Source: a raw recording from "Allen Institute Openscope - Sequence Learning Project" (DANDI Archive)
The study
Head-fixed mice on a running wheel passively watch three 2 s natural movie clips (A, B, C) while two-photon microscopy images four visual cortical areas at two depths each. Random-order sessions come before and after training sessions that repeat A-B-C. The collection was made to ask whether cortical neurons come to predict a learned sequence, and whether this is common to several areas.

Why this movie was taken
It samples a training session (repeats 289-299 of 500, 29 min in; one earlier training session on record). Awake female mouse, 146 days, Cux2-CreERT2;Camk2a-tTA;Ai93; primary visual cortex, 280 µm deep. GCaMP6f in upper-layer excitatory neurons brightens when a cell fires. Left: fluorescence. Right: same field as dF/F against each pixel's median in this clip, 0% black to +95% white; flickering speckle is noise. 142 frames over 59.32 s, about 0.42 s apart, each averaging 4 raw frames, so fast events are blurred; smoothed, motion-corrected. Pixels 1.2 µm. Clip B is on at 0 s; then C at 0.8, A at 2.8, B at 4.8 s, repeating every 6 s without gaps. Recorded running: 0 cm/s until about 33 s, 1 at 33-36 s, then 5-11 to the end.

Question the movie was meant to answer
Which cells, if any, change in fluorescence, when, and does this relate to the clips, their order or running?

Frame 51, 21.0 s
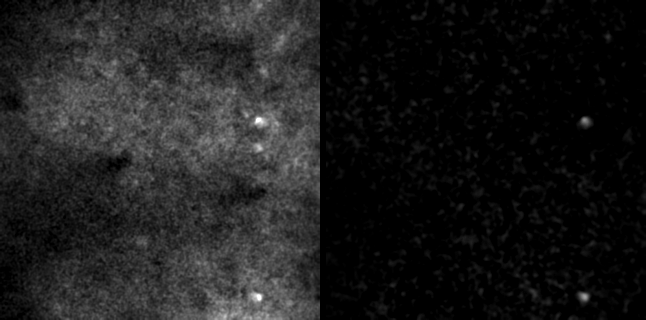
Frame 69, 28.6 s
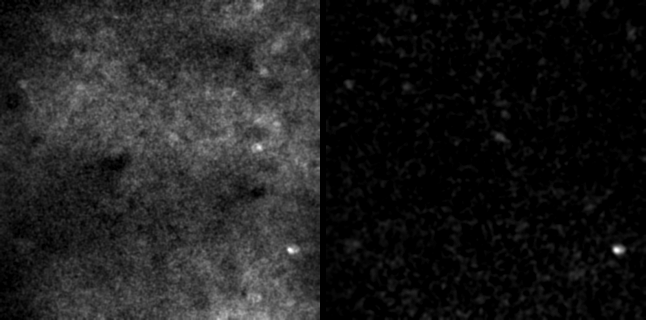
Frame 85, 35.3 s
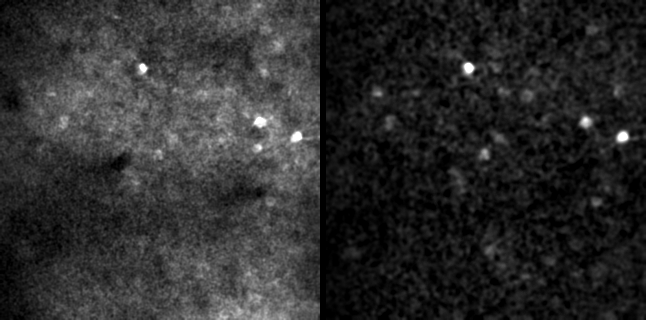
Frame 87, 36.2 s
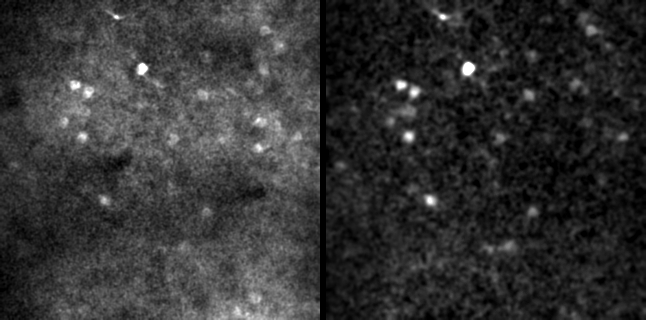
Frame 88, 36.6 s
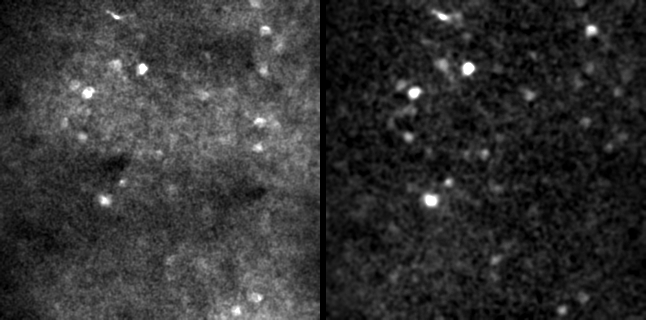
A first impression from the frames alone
Two distant neurons seem to fire together across cycles, whatever the clip. Comparing positions across the sheets, the same more central soma is moderately active at 20.2 s (C), 23.6 s (B), faintly at 35.3 s (B), at 39.1 s (A) and at 44.2 s (C). At the first four times the upper high-resting cell is strong or saturated; at 44.2 s it is not, but it jumps within 0.8 s. The notes followed the high-resting cell but not this partner. Both cells ignore clip phase in similar ways, while near neighbours often fire separately. Co-firing that is not tied to a clip suggests a shared recurrent assembly or shared feedback input, but only a few events were matched by eye and general excitability could produce them.

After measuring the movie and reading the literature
Two distant visual neurons often brighten together
In one minute of recording from a mouse's visual cortex, one nerve cell brightened eight times, six of them while a second cell 0.1 mm away was also bright, during different film clips; much of this link is shared with wider network activity, and whether it lasts across days is untested.

Needed but not possible: the full 500-repeat traces and any pupil or face record. Removing several population components, which could be run, went partly against the claim.

The first reader suspected that a bright soma (H) and a dimmer one (P), about 0.1 mm apart, fire together whatever the clip. P is a real soma-sized source and brightens at all five times named. It has 8 event peaks; H is bright at 6 of 8, silent at 31.6 s, and rises 0.8 s after P at 44.2 s. These joint events fall in all three clips.

The correlation is 0.59-0.63 over the clip. Because both cells are quiet early and late, the fair test uses only 18-48 s: r 0.46, above all 67 shifts. It holds while the mouse is still (18-33 s, r 0.62, above all 31 shifts, two joint events) but not in 33-48 s (r 0.30, p 0.097). Removing clip phase changes nothing; removing running changes nothing and the population mean little (0.55-0.56). Removing five or ten population components lowers r to 0.35 or 0.30. Much of the link is therefore shared with wider activity, and a narrower part may remain.

The pair is not exceptional. Of 316 active pairs at this distance, 4.1% are as correlated, and a blind search reaches 0.76 by chance.

In two recordings of the same field on other days, there is one joint event each. P ranks first of 261 as H's held-out partner, but without that event r is 0.15 and 0.03, and overlap p values are 0.25 and 0.03. The grey-screen event begins just after a clip-to-grey change, though only 1 of 6 such changes shows it. Persistence over days is untested in any useful sense.

Could processing create it? Averaging four raw frames makes firing up to 0.4 s apart look simultaneous, so synchrony is not shown. Smoothing and motion correction cannot join somata 100 µm apart, and shift is at most 0.2 px. H is clipped in 24 frames, so its amplitudes are lower bounds. Traces came from the left panel, not the dF/F display. The one-minute excerpt is the main limit.

Seen: six joint events of eight, in one pair. Inferred: a shared drive not tied to the clip (about 45%), with population state close behind (35%). Recurrent wiring and feedback are untested. The nearest paper opened, PMC13012721, already shows noise correlations that carry over between stimuli in mouse V1, so this is a single example of a known kind.

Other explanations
1. Shared population state, arousal or excitability (about 35%). For: several population components remove about 40% of r here and most of it in rec_16015300; the running half is not above chance; 16-26 other cells are active at 35.3-39.1 and 44.2 s, 13 at the joint event in rec_16015300. Against: one other cell active at 23.6 s, two in rec_16015348; r 0.55-0.56 after the population mean.
2. Chance, from picking a pair by eye (about 17%). For: r below the search-wide chance maximum; two events carry the still half; pair correlations barely agree between movies (0.02-0.05). Against: windowed shift test, held-out rank.
3. Shared visual drive (about 2%). For: the joint event in rec_16015348 follows a clip-to-grey change at 14.8 s, so a transition response is possible there. Against: it occurs at 1 of 6 such changes (p 0.27); phase removal leaves r unchanged in this clip.
4. Artefact, or processes of one cell (about 1%): see projection note in the full report.

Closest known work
Nearest: PMC13012721 (opened, passages only): V1 and higher-area layer 2/3 noise correlations carry over between gratings and naturalistic videos (0.22, versus 0.084 for signal correlations), persist after removing arousal and depend weakly on distance; a model favours recurrent connections. Same: pair co-variation not tied to stimulus. Differs: thousands of neurons and arousal measured; here one pair in one minute. Left as new: only this particular pair, no new principle.

PMC8376248 (opened, passages only): layer 2/3 visual cortex ensembles, spontaneous and evoked; over half stable, about 68% of neurons in stable ensembles preserved over weeks. Same: co-active sets on several days. Differs: blue screen and gratings, ensemble statistics, far more data.

PMC8397766 (opened, passages only): signal correlations to a movie change over weeks; noise-correlation drift could not be settled. A caution about stability.

PMC4725109 (not opened; abstract): anaesthetised cat V1 noise correlations reflect low-dimensional population dynamics; fits rival 1.

Miller et al. 2014 is cited in PMC8376248 and PMC13012721; not found by search, not read.

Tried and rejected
Motion: at most 0.2 px. Running and clip phase: r unchanged. Population mean and neuropil: r 0.55-0.56, but several components cut it to 0.30-0.35. A stable larger ensemble: no third cell clearly active at P's events in all three movies. A stable field-wide correlation map: 0.02-0.05 between movies. Grey-onset response: 1 of 6. Whole-clip shift test and the 0-in-20,000 held-out result at face value: rejected, because activity is confined to part of the clip and one event carries each held-out movie. Held-out alignment of P with H onsets within 2 frames: chance 0.106 per movie, distances 0 and 3 frames, so only 1 of 2 passes.

In a check the H region sat 4 px low because of the clipped plateau; centred, r is 0.59 not 0.63. P is dim at rest; its identity in the other sessions (local match 0.84 and 0.80) is likely, not certain.

